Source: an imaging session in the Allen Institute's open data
# Familiar pictures set how active VIP interneurons can be, for seconds at a time

VIP interneurons in mouse visual cortex are best known for firing when the animal runs. In this patch of primary visual cortex, in a mouse that ran a great deal, running mattered far less than which picture had lately been on the screen. Three of eight familiar photographs held the cells almost silent. Under another, their activity climbed for about six seconds and stayed high through the blank gaps between flashes, approaching the level seen on an empty screen. A silencing picture shut that activity down within a flash or two. The cells were most active of all on the plain grey that followed the hour of pictures.

The simplest reading is that these cells have a standing drive, and that each picture applies a brake of its own strength, one that grips quickly and lets go slowly. The activity is measured, in one session in one mouse. The brake is an inference.

## The circuit and the experiment

VIP cells, named for the vasoactive intestinal peptide they make, are inhibitory neurons that mainly inhibit other inhibitory neurons. Their chief targets are somatostatin cells, which inhibit the dendrites of excitatory pyramidal cells and also inhibit VIP cells in return. Active VIP cells are therefore thought to make the local cortex more responsive. Earlier work shows that high-contrast patterns drive somatostatin cells and suppress VIP cells, whereas faint patterns can excite VIP cells (Millman and colleagues, eLife, 2020).

The mouse was a five-month-old male whose VIP cells made the calcium indicator GCaMP6f. One plane in layer 2/3, 175 micrometres deep, was imaged 31 times a second for 75 minutes. It held 16 labelled sources. Twelve look like cell bodies and four look like dendrites; all are called cells here.

The mouse had been trained to lick when a flashed picture changed, and had seen these eight pictures in 18 earlier sessions. On this day it only watched, free to run, with no reward. A picture appeared for a quarter of a second, followed by half a second of grey, and typically repeated about twelve times before another replaced it. The hour contained 356 changes and 182 omitted flashes. Five minutes of plain grey came before and after, and a short film repeated ten times closed the session.

Activity is given as the percentage rise in fluorescence above a cell's quiet level, after subtracting the glow of the surrounding tissue. The percentages are useful for comparison but are not firing rates, and sparse firing can go unseen. Population activity is the mean of all 16 cells. The pictures are numbered here from the one that allowed the most activity to the one that allowed the least.

## Each picture sets a level that the cells share

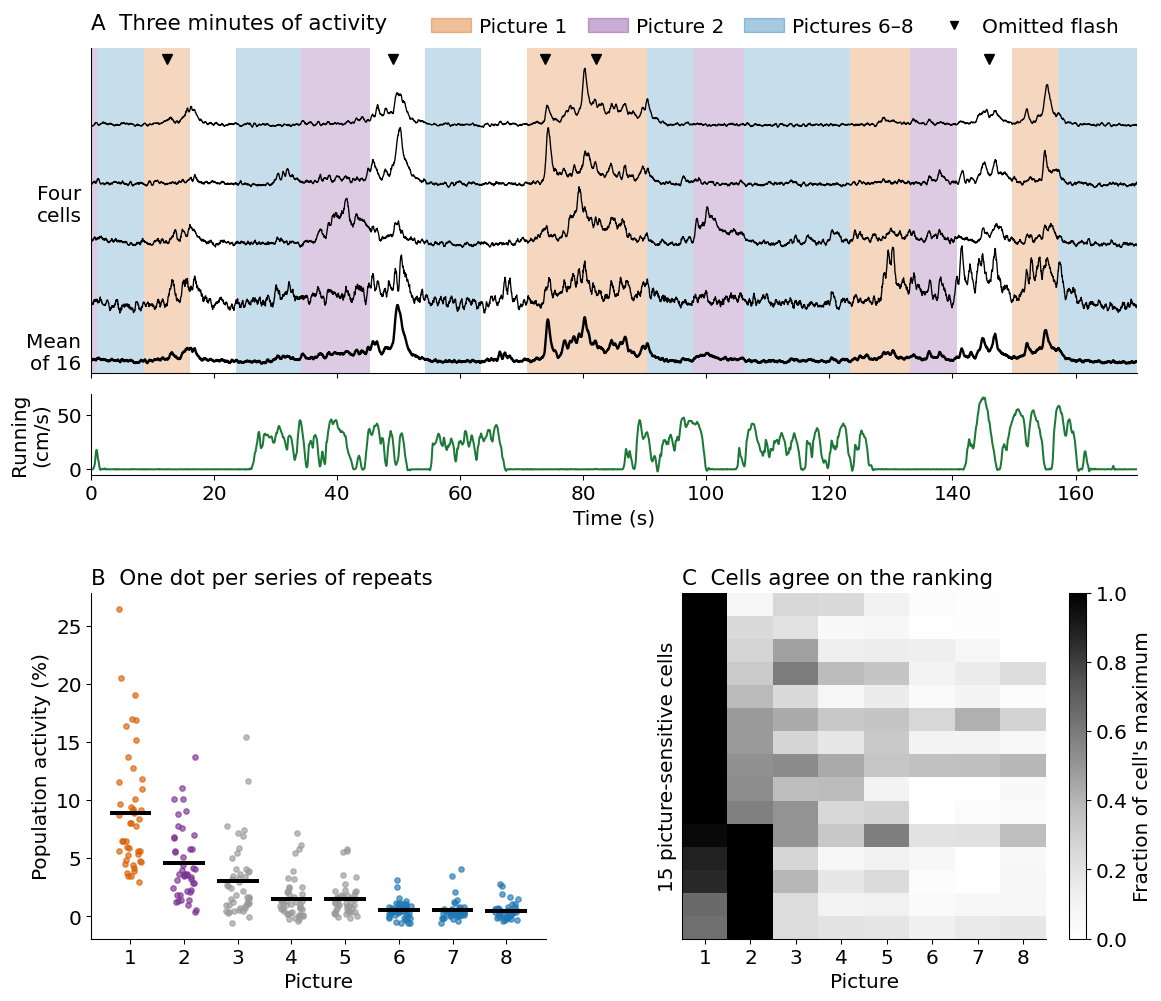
The cells rose and fell as the pictures changed (panel A; each trace is scaled to its own peak, and white marks pictures 3 to 5). Once a picture had been shown three times, the population averaged 8.9% under picture 1, 4.6% under picture 2 and 3.0% under picture 3. It averaged 1.5% under pictures 4 and 5, and only 0.5% under pictures 6, 7 and 8 (panel B). Picture identity accounted for 53% of the variation from one series of repeats to the next, where shuffled labels rarely exceeded 4%. All 45 series of picture 1 rose above the level that bounded 95% of the series of pictures 6 to 8. The eight levels were nearly the same in the first and second half hours (correlation 0.98).

The cells largely agreed with one another (panel C). Fifteen of the 16 distinguished the pictures, and the remaining one was almost inactive. Ten were most active under picture 1. The other five leaned towards picture 2, though none reliably preferred it to picture 1. The preferences of a typical pair correlated at 0.89, and the cell bodies alone gave the same overall pattern.

These levels did not look like ordinary visual responses. Under every picture, the population crept upward late in the grey gap, peaked about 60 milliseconds after the next flash began, and then fell. This ripple is known from VIP cells viewing familiar pictures (Garrett and colleagues, eLife, 2020). Here it averaged only 0.7 percentage points, less than a tenth of the range across pictures. During the gaps, with the same grey on the screen, the population stood at 8.8% after picture 1 and 0.4% after pictures 6 to 8. Part of that is the lingering of calcium, but the cells also produced fresh activity in the gaps.

Behaviour does not explain the levels. Running speed, pupil size, horizontal gaze and brain movement did not differ reliably between pictures. Vertical gaze differed slightly, but allowing for it left the levels intact. Picture 1 stood out as clearly when the mouse was still as when it ran.

A shared ranking suggests a shared input. The likely candidate is inhibition from somatostatin cells, which pool the activity of many nearby pyramidal cells. On that view, picture 1 is simply the picture that recruits the least inhibition in this patch, perhaps because the part of it that the patch sees has little contrast. This is a guess, since neither the pictures themselves nor the somatostatin cells were available to examine.

## Activity returns slowly and is cut off at once

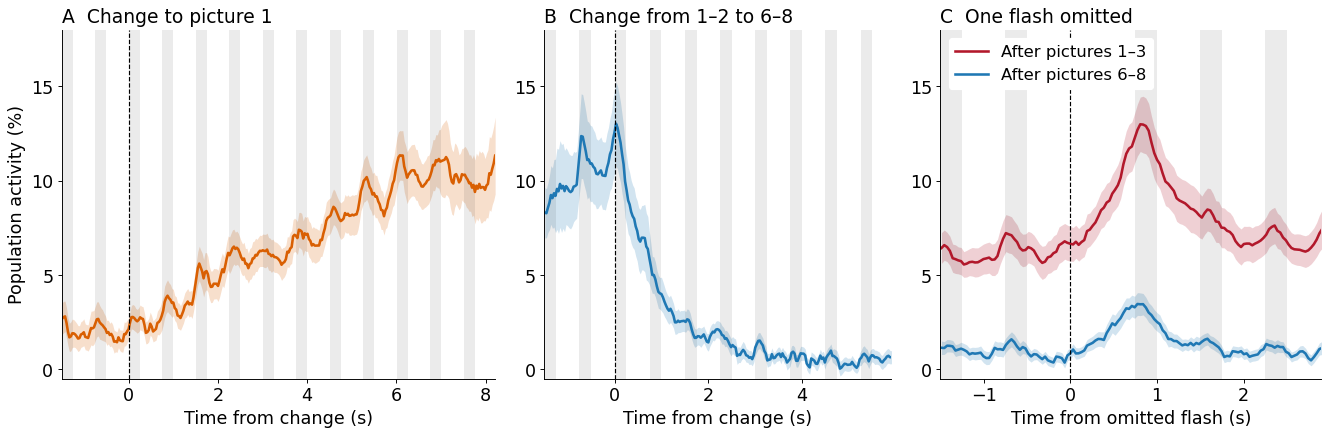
When picture 1 arrived, the cells at first did almost nothing. The population stood at 2.4% on the first flash, 6.0% on the fourth and 10.4% on the ninth (panel A; grey stripes mark flashes and coloured bands show standard errors). It took 3.3 seconds to get halfway, with a 95% interval of 1.7 to 4.6 seconds. Single series were burstier than this average, but in 32 of 39 the later flashes carried more activity than the third and fourth. Picture 2 produced a weaker climb, and the other six produced no reliable one.

The way down was much quicker. On 37 occasions picture 1 or 2 gave way to one of the silencing pictures, and activity halved in about 0.75 seconds (panel B). Much of even that delay is probably calcium clearing away. Firing, as estimated from the sharp rises in the signal, fell by three quarters during the first flash and its gap, and was undetectable during the second unless that flash was omitted. The quick fall also shows that a sluggish indicator is not enough to explain the slow climb.

Change in itself did not excite the population. Averaged over all changes, activity dipped by 0.5 points, and a switch from one silencing picture to another did nothing measurable.

Two mechanisms could produce the climb. Inhibition left by the previous picture may take seconds to fade. Alternatively, the contest between VIP and somatostatin cells may tip gradually, as each gain in VIP activity weakens the cells that oppose it. Other work has found that VIP responses grow over a few seconds of continuous stimulation while most somatostatin responses decline (Heintz and colleagues, Nature Communications, 2022). The present cells show growth on a similar timescale that carries across repeated blank gaps.

One cell may be excited directly. It jumped by about 8 points on average within the first flash and gap of picture 2, although four large bursts supplied most of that.

## A missing flash releases the cells, by an amount that depends on the last picture

When a flash was omitted, 13 of the 16 cells ramped upward, as expected from earlier studies. The population gained 4.4 points on average over 167 isolated omissions. It departed from its usual course about 0.2 seconds after the flash was due, and kept rising until about 0.1 seconds after the next real flash began.

The ramp was not a fixed signal. It added 5.6 points after pictures 1 to 3 but only 2.5 points after pictures 6 to 8 (panel C above; p = 0.008, although a comparison across all eight pictures separately fell short of significance). Pictures 4 and 5 gave 4.8. The peak of an omission among silencing pictures, 3.3%, was well below the everyday level under picture 1, so the summed level of these cells is an ambiguous sign that anything has gone missing. The ramp was also unreliable: only 37% of omissions produced a rise beyond the range of 95% of ordinary flashes.

These features fit recovery from suppression, in which a stronger brake leaves less recovery in the same time, although the indicator may also understate rises from near silence. Electrical recordings in this task likewise found that visual cortical neurons ramp straight through the moment of omission (Nitzan and Buzsáki, Science Advances, 2025). An added contribution from expectation cannot be excluded, because the rhythm of the flashes never varied.

## The balance between two pictures shifts across the patch

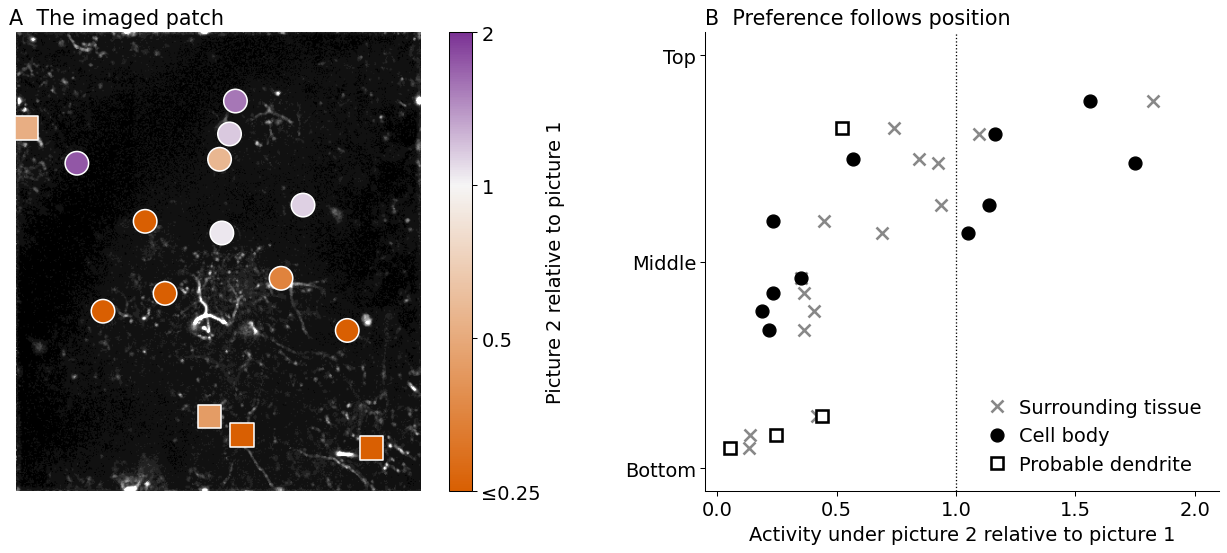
The cells' main disagreement, over picture 1 versus picture 2, followed their position. In the lower half of the imaged patch, all seven picture-sensitive cells favoured picture 1, and picture 2 typically allowed them only 0.23 times as much activity. In the upper half the two pictures were about equal, with a median ratio of 1.09 over eight cells. All five cells that leaned towards picture 2 lay there.

The rank correlation between preference and position was 0.77. Shuffled positions gave so strong a gradient, in any direction, only 1 to 3% of the time. The gradient appeared in both half hours and among the cell bodies alone. The surrounding tissue, a mesh of fine VIP branches, showed it too (0.86), although some of those branches belong to the same cells. From only 0.3 seconds of grey gap, the pattern across cells revealed which of the two pictures had just been shown in 80% of held-out cases.

Primary visual cortex holds a map of the visual field, so the two sides of the patch see slightly different parts of each picture. The likely explanation is that the brake is local, set by what falls on each small region. If so, VIP activity forms a coarse, slowly updated map of the scene, which a single brain-wide arousal signal could not supply. Receptive fields were not measured and the pattern was noticed after the fact in just 15 cells, so this finding most needs repeating.

## A blank screen releases the cells, and picture 1 comes close

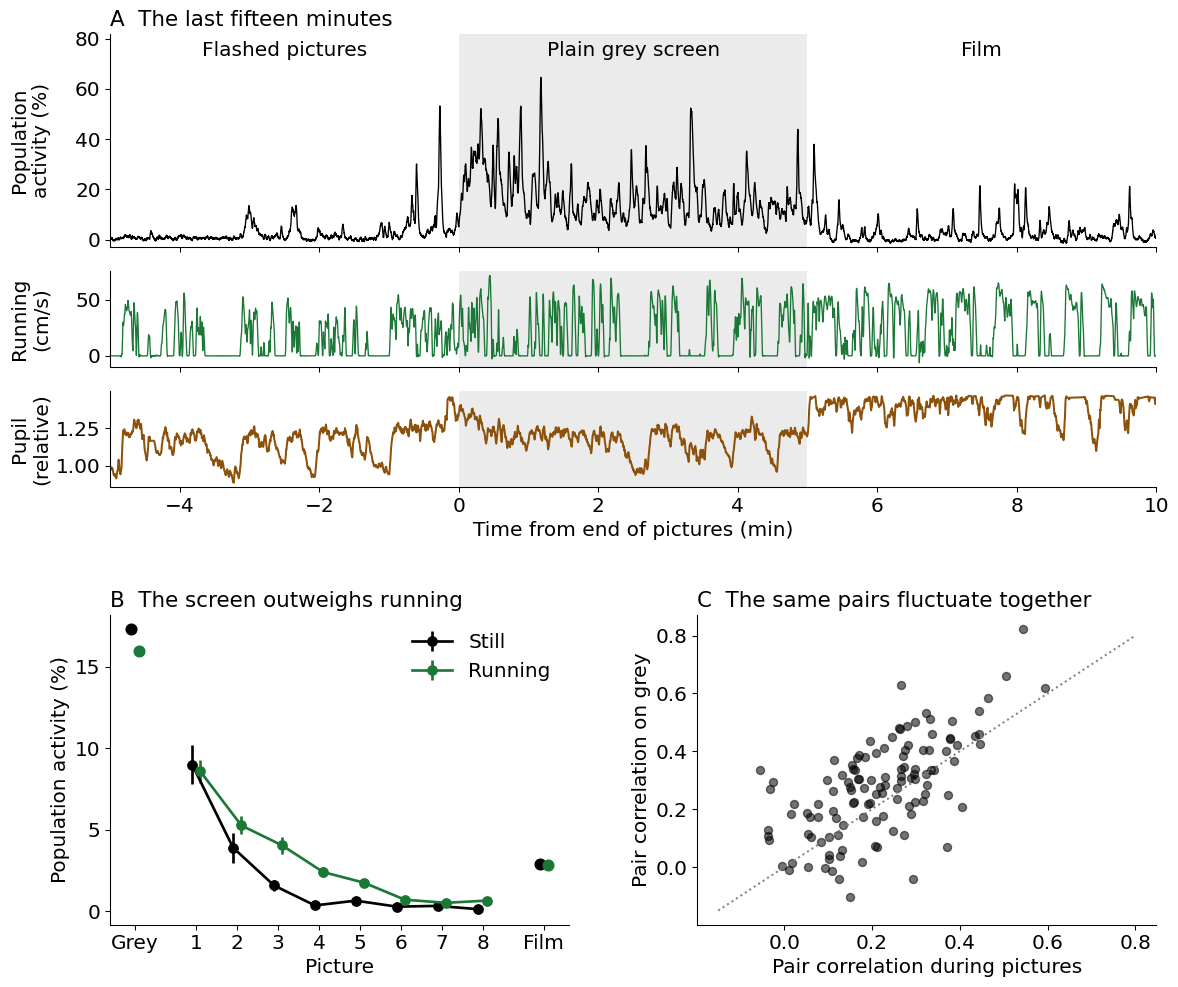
When the flashes ended, population activity rose from 2.6% in their last five minutes to 16.6% over five minutes of grey (panel A). All 16 cells increased, and 13 exceeded their average under their own best picture. This one rise took 10 to 20 seconds to crest, which fits a slow release. Activity averaged 25% in the first minute and was still 14% in the last two, long after any flash could reasonably have been expected.

Arousal does not account for the rise. At matched pupil sizes, the population stood at 16.3% on grey and 3.1% during the preceding flashes. The difference held both during running and at rest.

Grey did not always clearly beat picture 1, however. The opening grey period averaged about 8.5%, against 7.5% under picture 1 in the first half hour. In the second half hour picture 1 levelled off near 12%, close to the last minutes of the final grey. It still seems to brake a little, since omitting it added about 6 points.

Why the two grey periods differed is unclear. Activity dropped by only 3.7 points from the minute before the flashes began to the minute after, whereas it rose by 18.4 points across their end. An hour of stimulation may leave a rebound, or the standing drive may have grown: the pupil widened by about a quarter over the hour. The focus also seems to have drifted, so the session cannot separate these possibilities.

The film brought the population back to 2.9%, lowering every cell, with brief escapes most clearly near the end of the clip. Unexpectedly, the mouse's running also locked to the film, peaking mid-clip and stopping near the end. Ten cells followed the film reproducibly even with running allowed for, so its scenes may differ in their grip, as the still pictures do.

## Arousal adjusts the level, and running divides the cells

The mouse ran for 59% of the picture hour, averaging 33 centimetres per second when it did. Yet running alone predicted less than 1% of the flash-to-flash variation in population activity in held-out stretches, and pupil size at most 2%. The recent sequence of pictures predicted 31%. Pictures, omissions and behaviour together reached 41%. When the largest bursts were given less weight, running rose to 6% and pictures to 41%.

Running did have an effect (panel B above). Under the middling pictures 3 to 5, it lifted the population from 0.9% to 2.7%. Under the silencing pictures it added only 0.4 points, as expected if a modest push cannot overcome a strong brake. Under picture 1 the population stood at 9.0% at rest and 8.6% during running, a flat average that hid opposite effects in different cells.

That division was plainest on the final grey screen. Running usually raises the activity of most VIP cells under these conditions (Dipoppa and colleagues, Neuron, 2018). Here six cells were reliably less active during running, with correlations near −0.3, and four were more active, two of them reliably. The brightest cell fell from 59% at rest to 31% during running. The pattern across cells repeated in both halves of the grey period (0.88) and under picture 1 (0.90). There, running doubled the activity of the four cells, while the six tended to fall.

Running does shift the brain slightly, but movement is an unlikely cause. Under the silencing pictures, the same bright cell's signal changed by less than half a point with running. Running may instead recruit inhibition onto some VIP cells, which shows only when they have activity to lose. The opening grey period, spent mostly running, showed little such suppression.

Apart from its slow widening over the hour, the pupil tracked the population better than the legs did. For a given picture, activity correlated with the faster pupil changes at 0.27 once running was allowed for, but with running at 0.1 or less once they were allowed for. Omission ramps were about twice as large in the third of trials with the widest pupil as in the third with the narrowest, 6.9 against 3.2 points. They were similar during running and rest. Acetylcholine and noradrenaline, whose release accompanies pupil dilation, are plausible carriers. Rapid eye movements, about 700 during the pictures, produced no net change in the population.

## The cells keep their partners without a stimulus

On the final grey screen, the cells fluctuated together in irregular bursts. The average pair correlated at 0.27, against zero for time-shifted traces, and one common pattern carried about a third of the variation. During the flashes, fluctuations around each picture's usual level were correlated to a similar degree, 0.22.

The same pairs were close in both conditions (panel C above). Across all 120 pairs, coupling on grey predicted coupling during pictures with a correlation of 0.64. The match survived allowing for running, pupil size and brain movement on grey, and it was not simply that some cells correlate with everything. Coupling on grey also predicted which cells varied together from one omission to the next (0.42). Neighbours were not reliably more coupled than distant cells. The tightest pair on grey, at 0.82, were two clearly separate cell bodies.

The pictures therefore seem to admit more or less of an activity whose structure already exists in the circuit. Shared excitatory inputs, shared inhibition or connections among the VIP cells could each supply that structure.

## What this suggests about the circuit

In this mouse, the recent contents of the screen set the level of VIP activity, arousal adjusted it, and stable couplings between cells shaped its fluctuations. One process, quick suppression followed by slow recovery, could account for the ripple between flashes, the omission ramp, the climb under picture 1 and much of the surge on grey. Whether it depends on familiarity is untested here.

If these cells disinhibit pyramidal neurons as they do in other experiments, a patch of cortex that has received little effective input for several seconds would gradually become more sensitive. It would lose that sensitivity within a second when strong input returned. The same picture would then meet a differently prepared cortex depending on what preceded it. Recording somatostatin and pyramidal cells alongside VIP cells, while varying local contrast, would test this directly.

